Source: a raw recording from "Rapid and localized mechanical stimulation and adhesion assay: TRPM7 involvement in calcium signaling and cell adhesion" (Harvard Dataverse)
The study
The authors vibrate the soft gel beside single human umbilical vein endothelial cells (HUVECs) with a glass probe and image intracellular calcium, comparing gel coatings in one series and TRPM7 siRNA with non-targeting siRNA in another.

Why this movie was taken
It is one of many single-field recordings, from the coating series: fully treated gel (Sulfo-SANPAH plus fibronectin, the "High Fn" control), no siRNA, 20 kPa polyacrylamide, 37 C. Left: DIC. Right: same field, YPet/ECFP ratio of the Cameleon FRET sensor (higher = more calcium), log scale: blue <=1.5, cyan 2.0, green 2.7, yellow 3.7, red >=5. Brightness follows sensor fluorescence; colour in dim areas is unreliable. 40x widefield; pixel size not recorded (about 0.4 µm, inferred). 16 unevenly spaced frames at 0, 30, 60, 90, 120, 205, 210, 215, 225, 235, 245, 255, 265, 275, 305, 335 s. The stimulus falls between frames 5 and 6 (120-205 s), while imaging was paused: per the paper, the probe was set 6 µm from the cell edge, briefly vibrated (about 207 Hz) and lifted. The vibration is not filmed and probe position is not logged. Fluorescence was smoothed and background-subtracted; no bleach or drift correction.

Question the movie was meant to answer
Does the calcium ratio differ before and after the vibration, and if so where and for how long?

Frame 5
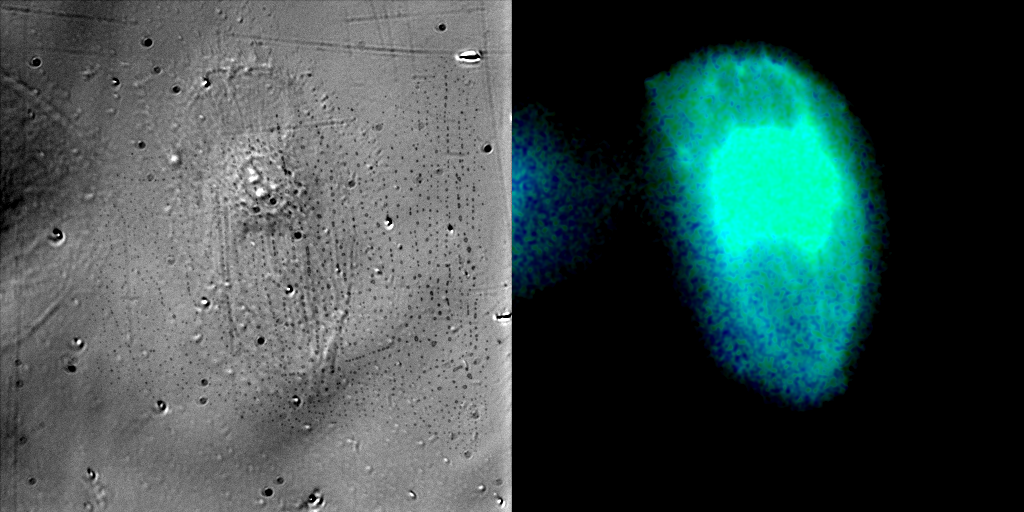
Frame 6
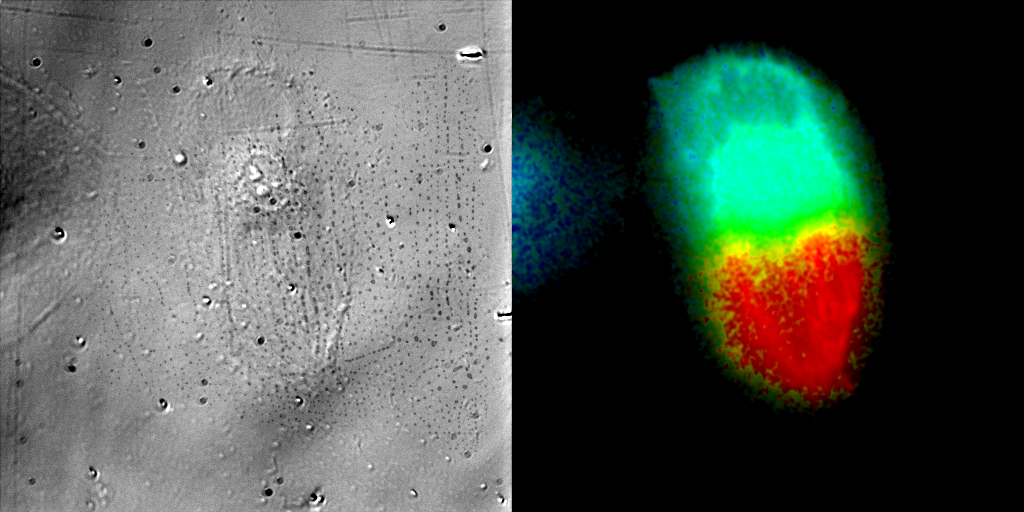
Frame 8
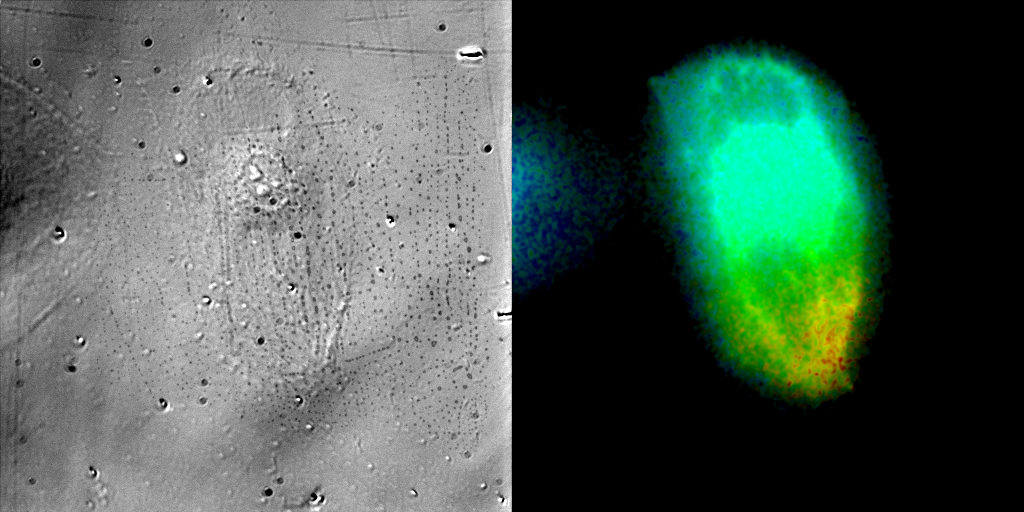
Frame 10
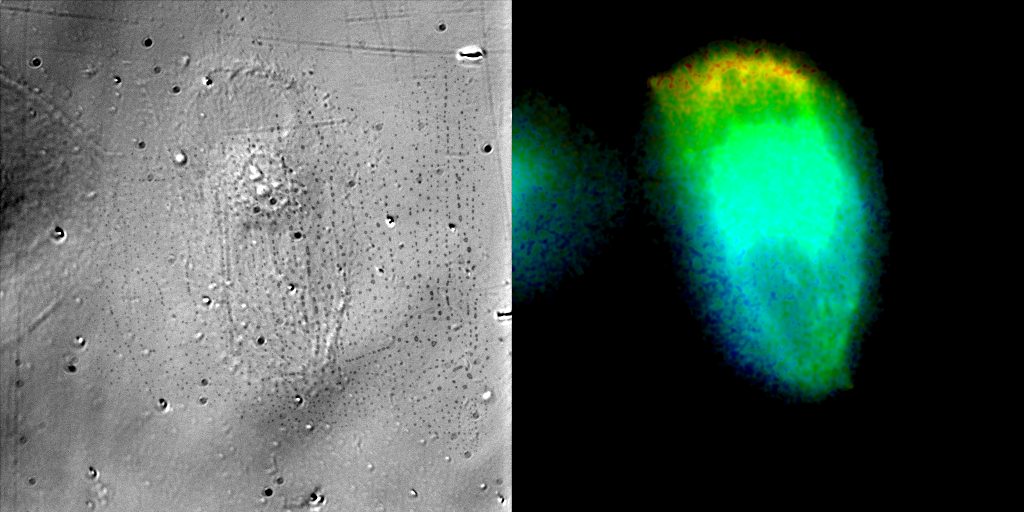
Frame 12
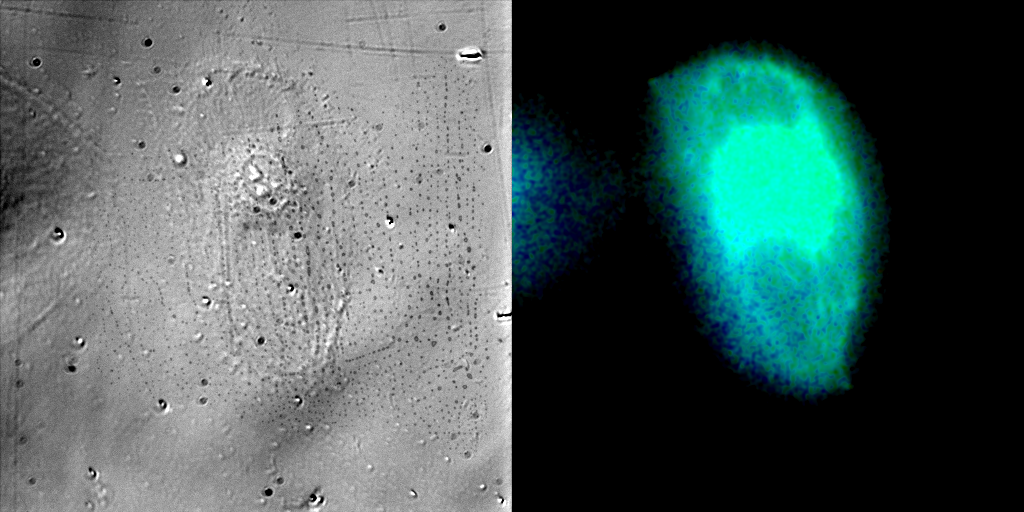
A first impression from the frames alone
The neighbour appears ahead in phase of the cell's second rise, which starts on the side nearest the neighbour. Seen in frames: the neighbour is at rest at 215 s, high over its whole visible part at 225 s and nearly recovered at 235 s. The main cell at 225 s is raised only at the neighbour-side shoulder and reaches its wider, stronger state at 235 s. The earlier notes said direction could not be told. The decay phase and the origin site together modestly favour the neighbour firing first, or both receiving a shared cue. Inference: the stimulated cell may have excited its neighbour (for example by ATP), which then re-excited the cell from outside, giving a delayed echo at the unstimulated end. Caveats: 10 s sampling, the neighbour's low signal and mostly out-of-view body, and possibly faster clearance in the neighbour.

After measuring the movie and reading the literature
Neighbour's calcium fades before cell's second rise
In one recording, about 20 seconds after a vibrated blood-vessel cell was first imaged, a neighbour and the far end of that cell both lit up with calcium and the neighbour faded about 10 seconds sooner than most of it, but 10-second sampling cannot show which began first or whether one caused the other.

What cannot be said first: cause and onset order. The tests they need (faster imaging, truly isolated cells, apyrase or a gap-junction block) cannot be run on this deposit's movies.

What is seen. In this one event the lower part of the stimulated cell is flooded with calcium by 205 s and clears over about 20 s. By 225 s the dim neighbour is high over its whole visible part (+1.50) and a hot spot has appeared on the main cell's upper-left shoulder (+1.17). By 235 s the neighbour is nearly back (+0.32) while the main cell's top rim peaks (+1.53). All 48 responding neighbour blocks are past their higher sample at 225 s, against 20 of 67 in the main cell's upper part. Similar clearance rates mean the lead is mostly one of phase. So the neighbour is ahead of most of the second rise but not demonstrably ahead of where it starts. The start site is on the neighbour's half but about 30 µm from the near-contact, whose facing margin is quiet. Baseline noise, bleed-through, background and drift do not explain it; smoothing cannot, though 10 s sampling and the cropped neighbour limit direction.

What speaks against an echo. In C6 the stimulated cell's second rise lies away from its only visible neighbour, which is silent. In C5 the left neighbour and a region at the opposite edge, apparently another cell, rise together while the stimulated process only decays. At 275 s this cell makes another local rise with the neighbour flat. Of five other movies, two show a delayed distant rise and none shows the neighbour-facing pattern; C2 and one low-fibronectin main cell are untestable.

Best account (inferred, 0.45). A shared delayed cue, perhaps ATP, fits delays of 20, 20 and 26 s in three movies of one dish and the joint switching-on of separate sites. The strongest re-rises mostly avoid strongly hit territory, 3% and 17% of chance overlap in this cell and C6, but weak re-rises in C6 do not, so a refractory explanation is only partial. Intrinsic late release at the less-used end (0.32) is nearly as good and better explains C6. The echo is about 0.1.

Source and literature. The text read measures one circle near the probe and discusses neither neighbours nor second rises. The nearest paper, PMC3531288, already has pulses between mechanically stimulated endothelial cells, refractoriness and an apparent second peak. What remains is a small subcellular description, unreplicated in its neighbour-facing form.

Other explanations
1. Intrinsic late release at the less-used end of the main cell, with the neighbour responding separately: about 0.32. For: C6 has it with the visible neighbour silent; 275 s rise. Against: coincidence within one interval here and in C5's two regions.
2. Neighbour-mediated echo (first reader): about 0.12. For: 48/48 neighbour blocks ahead of 47/67 main blocks; similar clearance. Against: onset unresolved, 20/67 main blocks are as early, facing margin quiet, hot spot about 30 µm from contact, C6 silent neighbour, no echo in C5's stimulated process.
3. Main cell leads, or gap-junction transfer: about 0.06. For: cells almost touch. Against: neighbour whole-body high while the main cell is local; contact zone low.
4. Chance coincidence of spontaneous activity: about 0.04. Against: this movie's 120 s baseline is flat. For: the 275 s rise, and one unexplained baseline pixel excursion in C2 (99.9th percentile 0.68, frame 4), not examined.
5. Display, bleed-through, background or drift artefact: about 0.01.

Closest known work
Nearest: PMC3531288 (passages opened). Same: a poked human endothelial cell passes calcium pulses to neighbours; cells cannot refire within about 17 s; one cell seemed to show a second peak where two pulses met; isolated late firing noted. Differs: contacting chains, whole-cell signals, no subcellular second rise. What is left as new is only the description of a second rise starting at the less-used end of the same cell in the interval a neighbour fires.
- PMC5640625 (passages opened): astrocytes; fast gap-junction spread nearby, slower ATP-borne transient rises farther out (about 9 µm/s). Differs: cell type, confluence, no return to the first cell in passages read.
- PMC13738708 (abstract-level text): endothelial laser injury; first ring carbenoxolone-sensitive, beyond needs ATP. Differs: injury, monolayer.
- PMC3203865 (passages): same lab and method; global or local responses.
- PMC4162354, PMC3408431 (not opened): corneal endothelial ATP waves.

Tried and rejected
- Background shift, bleed-through, drift: rejected.
- Faster neighbour clearance as the whole cause of its lead: rejected; neighbour is only modestly faster (4.7 against 3.7-3.8-fold per 10 s).
- "The neighbour began first": rejected as unproven; both at baseline level at 215 s, both high at 225 s, and 20/67 main blocks peak as early.
- "Second rises face the neighbour": counter-example in C6.
- "Second rise confined to spared territory", my own earlier reading: narrowed. A check's near-zero overlap and rank correlations (-0.94, -0.87) used a subtraction biased negative; the unbiased re-rise in a check supports it only for strong rises, and C6 shows none at low thresholds.
- Low-Fn 04-30 C3 as a negative control: rejected, colour floor.

